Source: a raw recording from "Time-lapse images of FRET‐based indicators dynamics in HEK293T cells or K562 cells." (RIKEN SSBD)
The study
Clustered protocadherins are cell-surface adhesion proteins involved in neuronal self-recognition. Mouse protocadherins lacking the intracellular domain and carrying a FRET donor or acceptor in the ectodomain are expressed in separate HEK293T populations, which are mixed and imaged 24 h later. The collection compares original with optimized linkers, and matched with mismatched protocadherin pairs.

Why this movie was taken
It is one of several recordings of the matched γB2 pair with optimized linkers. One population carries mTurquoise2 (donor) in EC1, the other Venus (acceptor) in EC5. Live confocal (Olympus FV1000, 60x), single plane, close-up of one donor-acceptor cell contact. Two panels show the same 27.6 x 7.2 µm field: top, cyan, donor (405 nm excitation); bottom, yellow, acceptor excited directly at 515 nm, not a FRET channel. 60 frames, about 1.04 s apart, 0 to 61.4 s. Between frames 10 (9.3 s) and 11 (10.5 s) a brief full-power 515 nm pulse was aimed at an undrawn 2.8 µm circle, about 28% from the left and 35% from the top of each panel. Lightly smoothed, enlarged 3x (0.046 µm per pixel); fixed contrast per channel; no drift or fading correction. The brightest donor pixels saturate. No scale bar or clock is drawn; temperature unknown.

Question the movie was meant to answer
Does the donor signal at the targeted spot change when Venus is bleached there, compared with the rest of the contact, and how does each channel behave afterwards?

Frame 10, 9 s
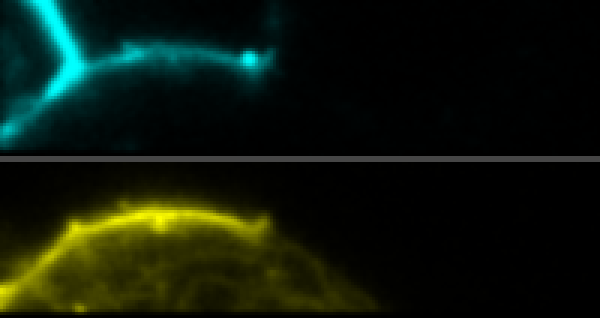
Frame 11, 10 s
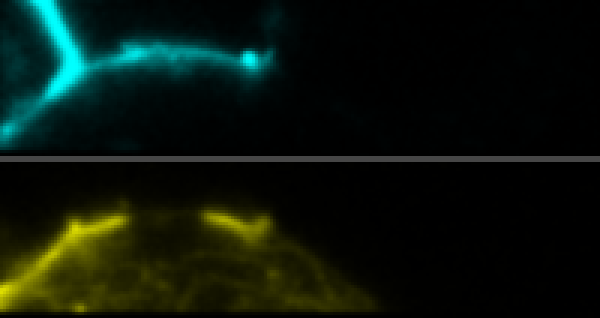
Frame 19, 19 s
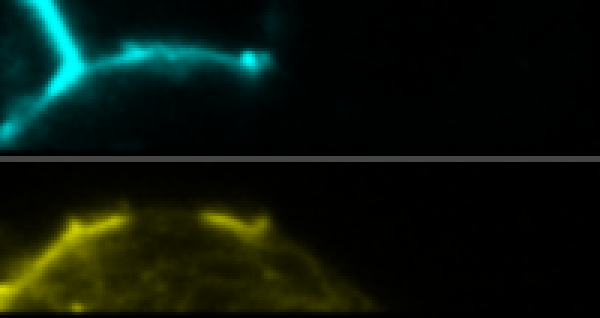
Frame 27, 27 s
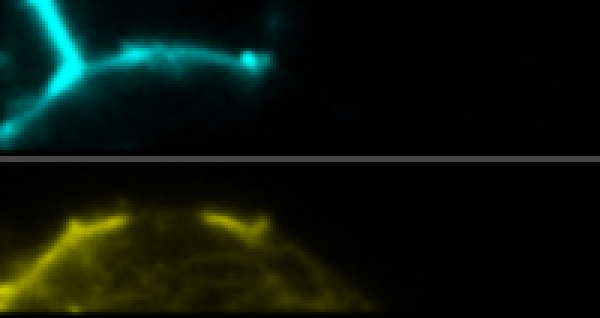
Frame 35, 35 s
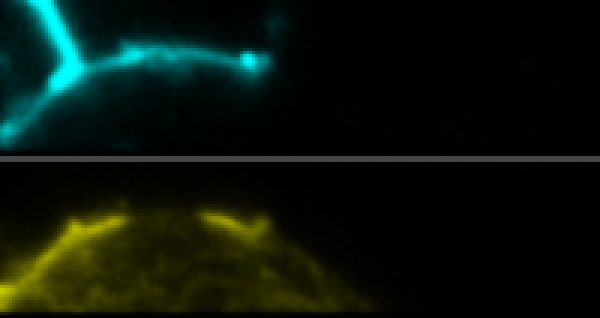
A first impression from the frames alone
A local, graded donor step that matches the loss of Venus and lasts. Seen: mTurquoise2 rises by about 30% in one frame step where Venus is lost, the gain shrinks across the gap edges to about 5% on the flanks, and it does not decay while Venus stays dark. Inference: this is dequenching of donors across the cell gap, with an apparent efficiency near 23%, an average that may include unpaired donors. Alternatives that would also be local and lasting are a cyan-emitting Venus photoproduct and a photoactivated donor, so the size of the true FRET part remains open.

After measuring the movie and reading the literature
Bleaching the acceptor brightens its partner, as designed
In all six movies examined, bleaching the yellow tag on one cell's adhesion protein made the cyan tag at the contact with the neighbouring cell brighten at that spot (by about 30% in this movie), the designed sign that the two tags lie within nanometres of each other, which the source paper already reports.

The tests that would settle the cause (donor-only and Venus-only cells under the pulse, mismatched pairs, donor lifetime) cannot be run on the movies provided. What follows separates what is seen from what is inferred.

Seen. Two cells touch along an arc; one displays protocadherin gB2 with mTurquoise2, the other gB2 with Venus. In the targeted circle the donor jumps 28% in one frame, against at most 4% between any other frames, without movement or saturation. On the crest Venus falls to 11% of its earlier level. The gain follows local Venus loss along the arc (r 0.97), falling to 2-6% on the flanks, near the noise of single columns. A step graded in this way occurs in 6 of 6 movies. It lasts to the end in 5 of 6; in one it falls by 8%. Donor-dominated membrane outside the pulse does not step in 3 of 3 movies. The movies are smoothed by 0.8 raw pixel, averaged here over columns or circles, and contrast-scaled. Smoothing blurs the edges of the graded profile, but none of these operations changes at frame 11, so they cannot create the step.

Inferred. The best explanation is dequenching of the donor across the cell contact (about 93% as main cause). Apparent efficiency is 23-36% in 4 of 4 optimized-linker movies and 14% in 2 of 2 original-linker movies at similar Venus loss. An artefact of the fluorophores should depend little on linkers, so it is capped near the 16% gain of the original pair, though the linker sets also differ in trimmed fluorophore ends. A cyan product of Venus should follow Venus, yet in the two movies where Venus per donor changes about twofold within the target, the gain stays 50 to 48% and 52 to 41%.

Against this reading: a two-term regression favours Venus loss over donor in 2 of 6 movies, donor-poor pixels give no limit on a photoproduct in two movies, and donor photoactivation of 10-15%, reported for CFP and Cerulean, could contribute part of the gain. The exact FRET share stays open, as the first reader said. The paper's mismatched pairs, which I could not see, showed no FRET.

Known. The source paper, PMC8593154 (opened), reports this effect: by caption, Fig. 2c-e shows images, time courses and means of 14.1% and 27.4%. N-cadherin was studied across junctions in the same way (PMC3847041), and regressing donor rise on acceptor loss is established (PMC3478510). Only the profile along the contact is not described in the passages read, and it is the expected spread of the laser. The observation is real and correctly read, and it is the intended readout, so interest is low.

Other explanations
1. Cyan-emitting Venus photoproduct: about 4% as main cause.
FOR: would be local, graded, lasting; YFP photoconversion is reported and disputed. Regression favours a Venus-loss term in 2 of 6 movies, and donor-poor pixels in other4 gain 0.34 per Venus unit lost, as on its contact (4.08/11.9), so that movie sets no limit; other5 gives 0.16 off the contact against 0.09 on it (2.31/14.7), also no limit. Those pixels are mostly blurred contact light.
AGAINST: in the 3 of 6 movies with Venus-rich donor-poor pixels near the target, gain per Venus lost is 0.05-0.08 against 0.17, 0.45, 0.58 on target (main, n=17 pixels; other2, n=35; other3, n=51), giving rough upper limits of 30%, 13%, 14% of the gain. Other2 and other3 gain stays near donor-proportional when Venus per donor doubles. In the main movie that ratio varies only 1.59-1.87, so its own test is weak.

2. Donor photoactivation by 515 nm: about 2.5% as main cause; a minor share is open.
FOR: CFP and Cerulean rise 10-15% after YFP-band light, close to the 16% gain of the original-linker pair; it would also be donor-proportional and graded, so a check does not exclude it.
AGAINST: it should be linker-independent, so the original-linker movies cap it at about 16% gain; the steps here and in the other optimized movies are 28% and 37-49%. Paper's mismatched pairs show no FRET.

3. Focus, drift, saturation or processing: under 1%. In the main movie centroid shift is at most 0.05 px and nothing in the circle saturates; donor-dominated membrane is flat in 3 of 3 movies. Other2 and other4 do have saturated pixel-frames in the circle (129 and 132), which would lower, not create, their gain.

4. Loss of Venus bleed-through: would lower the donor signal; rejected.

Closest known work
Nearest: PMC8593154 (opened): same constructs, assay, effect and efficiency. Left over: only the profile of gain along the contact, which is the expected spread of the laser and not a new finding.
PMC3847041 (passages opened): N-cadherin Cerulean/Venus in separate COS7 populations, acceptor-bleach FRET across junctions; same principle, different cadherin.
PMC3478510 (passages opened): LI-cadherin cis FRET in HEK293; regresses CFP rise on YFP loss, so the graded relation is a standard tool; cis, not trans.
PMC3072413 (passages opened): CFP and Cerulean brighten 10-15% after YFP-band light; discusses YFP photoconversion; mTurquoise2 not in the passages read.
PMC2571114 (abstract only): pixel-wise acceptor-bleaching FRET software.

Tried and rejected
Two-term regression (donor versus Venus loss): correlation 0.89-0.99; favours donor in 4 of 6 movies and Venus loss in 2 of 6. Not decisive.
Donor-poor pixels with the looser threshold: two movies (other4, other5) gave no limit on a photoproduct; mostly blurred contact light.
Gain against distance from the contact line: informative in 2 of 6 movies; gain in the main movie slides from 31% to 24%, and in other6 from 18% to 4% in the dimmest band.
Slow fading of flank Venus as a second dequenching test: 18-31% further Venus loss went with donor changes of -0.8 to +9.5%; inconsistent, confounded by membrane movement.
Absolute Venus/donor ratio across movies: each has its own display contrast.
Clipping of the left shoulder: no, column maxima at or below 241 of 255.

